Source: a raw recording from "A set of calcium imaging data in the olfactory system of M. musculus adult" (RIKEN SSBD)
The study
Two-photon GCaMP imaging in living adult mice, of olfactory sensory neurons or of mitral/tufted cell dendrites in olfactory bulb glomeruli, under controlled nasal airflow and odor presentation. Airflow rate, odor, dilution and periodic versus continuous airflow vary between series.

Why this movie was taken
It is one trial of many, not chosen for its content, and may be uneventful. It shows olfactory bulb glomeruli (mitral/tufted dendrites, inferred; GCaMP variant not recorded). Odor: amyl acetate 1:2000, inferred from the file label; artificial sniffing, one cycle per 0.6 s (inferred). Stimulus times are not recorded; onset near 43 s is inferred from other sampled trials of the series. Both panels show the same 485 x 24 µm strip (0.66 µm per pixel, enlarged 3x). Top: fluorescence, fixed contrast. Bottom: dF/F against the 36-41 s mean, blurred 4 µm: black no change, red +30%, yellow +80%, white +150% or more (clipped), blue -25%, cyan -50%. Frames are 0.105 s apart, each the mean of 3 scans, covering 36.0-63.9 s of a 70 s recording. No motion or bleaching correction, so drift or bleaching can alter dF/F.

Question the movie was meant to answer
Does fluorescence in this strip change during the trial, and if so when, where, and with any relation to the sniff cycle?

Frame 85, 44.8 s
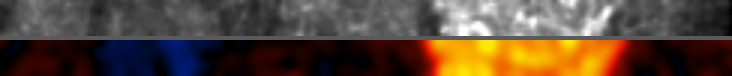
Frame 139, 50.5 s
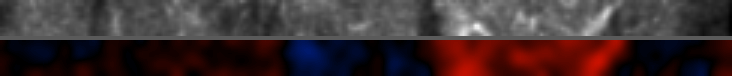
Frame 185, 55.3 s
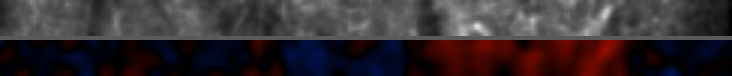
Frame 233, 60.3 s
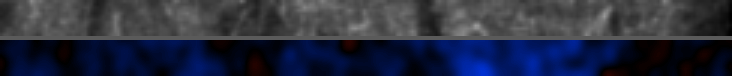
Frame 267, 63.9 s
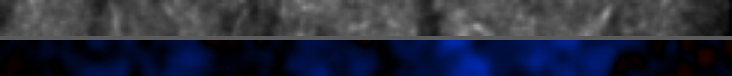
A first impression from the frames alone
At presumed odor offset the responder falls below its pre-odor level and loses its airflow rhythm for at least 8 s. Seen: the tufts fall from about +9% at 55.4 s to -7% at 56.1 s, settle near -10%, and stay there to 63.9 s. Their 0.6 s swing shrinks from about 2.5-3% to under 1%. The 70 µm far-end patch keeps cycling, so airflow continues. The deficit largely respects the glomerular borders, and the neuropil beyond them is only 2-3% low. Known: long odor exposure can weaken receptor neurons, and glomerular interneurons can inhibit tufts. Inference: the same receptor neurons may carry both odor and airflow signals, so odor desensitisation would also silence their mechanical response. If so, the below-baseline level is missing airflow drive rather than active inhibition. A 10% fall exceeds half of the lost rhythmic swing, so a tonic component must also be lost, or inhibition added.

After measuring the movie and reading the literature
After an odor, a glomerulus loses its airflow rhythm
In one trial, when a roughly 12-second odor response ended, the part of the mouse olfactory bulb that had responded dropped about 10% below its earlier brightness and lost about 70% of its pulsing with the airflow for about 8 seconds, while two other regions kept pulsing.

The cause cannot be tested in this movie: receptor axons were not imaged, and there are no blank, no-airflow or replicate trials. What follows is one offset in one responding area.

Before odor, three regions (B, D and E) pulse clearly at about 1.66 Hz, each with its own phase. D then brightens by about 70% from 43.6 s, adapts to about 7%, and falls from 55.5 s. It passes its earlier level within 0.3 s, reaches -7% by 56.0 s and settles near -10%, with a slight rise after 59 s. A, B and E are 0-3% low, C about 5%. The D rhythm falls from 2.37 to 0.65%, a loss of about 73%. In 13 µm tiles, 8 of 8 inside D lose 56-81% (the edge tile 27%), while 6 of 6 in B and 3 of 3 in E keep most of theirs, and the gray panel agrees. Image shift is about 0.05 real pixel. The observation stands; a small local focus change is not strictly excluded.

The leading reading is that long odor exposure desensitised the receptor neurons that also carry the airflow signal, so their contribution to the resting level is missing. Level and rhythm are low together, and the deficit map within D resembles the rhythm map (-0.73), but nearly as much the odor map (-0.64). Across the strip the match fails unless B is left out.

Is the lost rhythm large enough? In a linear pulse model it gives a 4-9% fall; by B's own relation between level and rhythm, only about 4%. The deficit specific to D is about 8%. So the first reader's demand for an additional tonic loss or inhibition is not proven, but it is not refuted either, and the B data lean towards it.

Two findings count against a simple story. The rhythm is not stationary: B weakens before odor and recovers. Region C also loses rhythm and level, but much of that begins before the odor, so I no longer attribute it to odor. D itself showed no such pre-odor dip.

The nearest paper opened places post-odor weakening of glomerular responses in receptor neurons (PMC4585128); others link suppressed tuft signals to reduced glutamate (PMC8059884) and resting activity to airflow (PMC13116878). What is left as new is the joint fall of resting level and airflow rhythm after odor. The likely source, Iwata 2017, could not be read and may show it. Two-colour imaging of receptor axons and tufts through a minute of recovery, with blank trials, would decide.

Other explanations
1. Lingering inhibition (presynaptic GABA-B/D2, periglomerular, short-axon cells), about 28%. For: the deficit may exceed what the lost rhythm gives (about 4% by B's slope); C is low too; slow partial recovery. Against: B and E keep full rhythm, 9 of 9 tiles, so it must be local.
2. After-effect of strong firing in the tufts (calcium-activated potassium current, transmitter depletion), about 12%. For: limited to the responder, map correlation with odor peak -0.64. Against: rhythm 2.90 late in odor. C is not good evidence against it, since its decline began before odor.
3. Local focus change, bleaching or blood absorption, about 6%. Against: fast fall (tau about 0.5 s), tiny shift, 0-3% change in A, B and E; none obviously removes a rhythm in 8 of 8 D tiles while sparing 9 of 9 B and E tiles. No structural marker, and D contrast fell.
4. Airflow/valve change or slow state change, about 4%. For: B and C shift in level and rhythm at 41-43.6 s before odor, so the rhythm is not stationary. Against: B and E keep amplitude and phase through 55.5 s.
Not separable: the pre-odor D rhythm may be trace odor in the line rather than a mechanical response.

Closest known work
NEAREST OPENED: PMC4585128 (passages): 30 s of odor lowers later mitral/tufted-layer odor responses for minutes while nerve stimulation is spared, so the loss is placed in receptor neurons. Same: post-odor weakening. Differs: tests odor responses; the passages show no airflow rhythm or resting level. Left as new: the joint fall of resting level and airflow rhythm after odor, in one trial.
PMC8059884 (passages): mitral/tufted calcium suppression usually goes with glutamate input below baseline. Differs: suppression measured during odor and up to 0.5 s after.
PMC13116878 (passages): resting glomerular activity depends partly on airflow-evoked receptor spiking; nostril plugging lowers it. No fast post-odor effect in passages; 30 min of odor had no group effect.
PMC7378796 (passages): sniff-locked GCaMP in receptor and mitral/tufted cells; no post-odor loss in passages.
PMC6768483 (passages): clean-air mechanosensory and post-odor vacuum responses; different.
PMC5719977 (passages): mitral adaptation to background odor, tested with a second odor.
PMC3578271 (passages): OFF and INHIBITED juxtaglomerular responses.
PMC7335155 (passages): receptor antagonism in mixtures.
Not available: Iwata 2017; Connelly 2015 (PMC4299258), whose title says odorant receptors underlie mechanosensitivity.

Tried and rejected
- Bleaching, whole-field drift, repeated frames as the cause: unlikely.
- Airflow stopping at offset: B and E continue.
- Complete loss of rhythm: about 27% remains, with slight recovery.
- My own first claim that no tonic loss or inhibition is needed: weakened by the B slope, which predicts about 4% of the roughly 8%.
- My own first claim that C-left lost its rhythm because of odor: withdrawn, the fall starts before odor.
- Deficit proportional to rhythm over the strip: fails with B included (r -0.21).
- Separating airflow from odor rhythm by phase during odor: not possible, phase drifts.
- Could processing have made it? The 36-41 s baseline is short and sets the size of the deficit; the excerpt hides earlier drift and recovery after 63.9 s. Blur spreads D signal to its borders. Averaging 3 scans at 0.105 s weakens but cannot exclude aliasing of a fast pulse. A fixed dF/F scale cannot remove a rhythm, and the gray panel repeats the result.

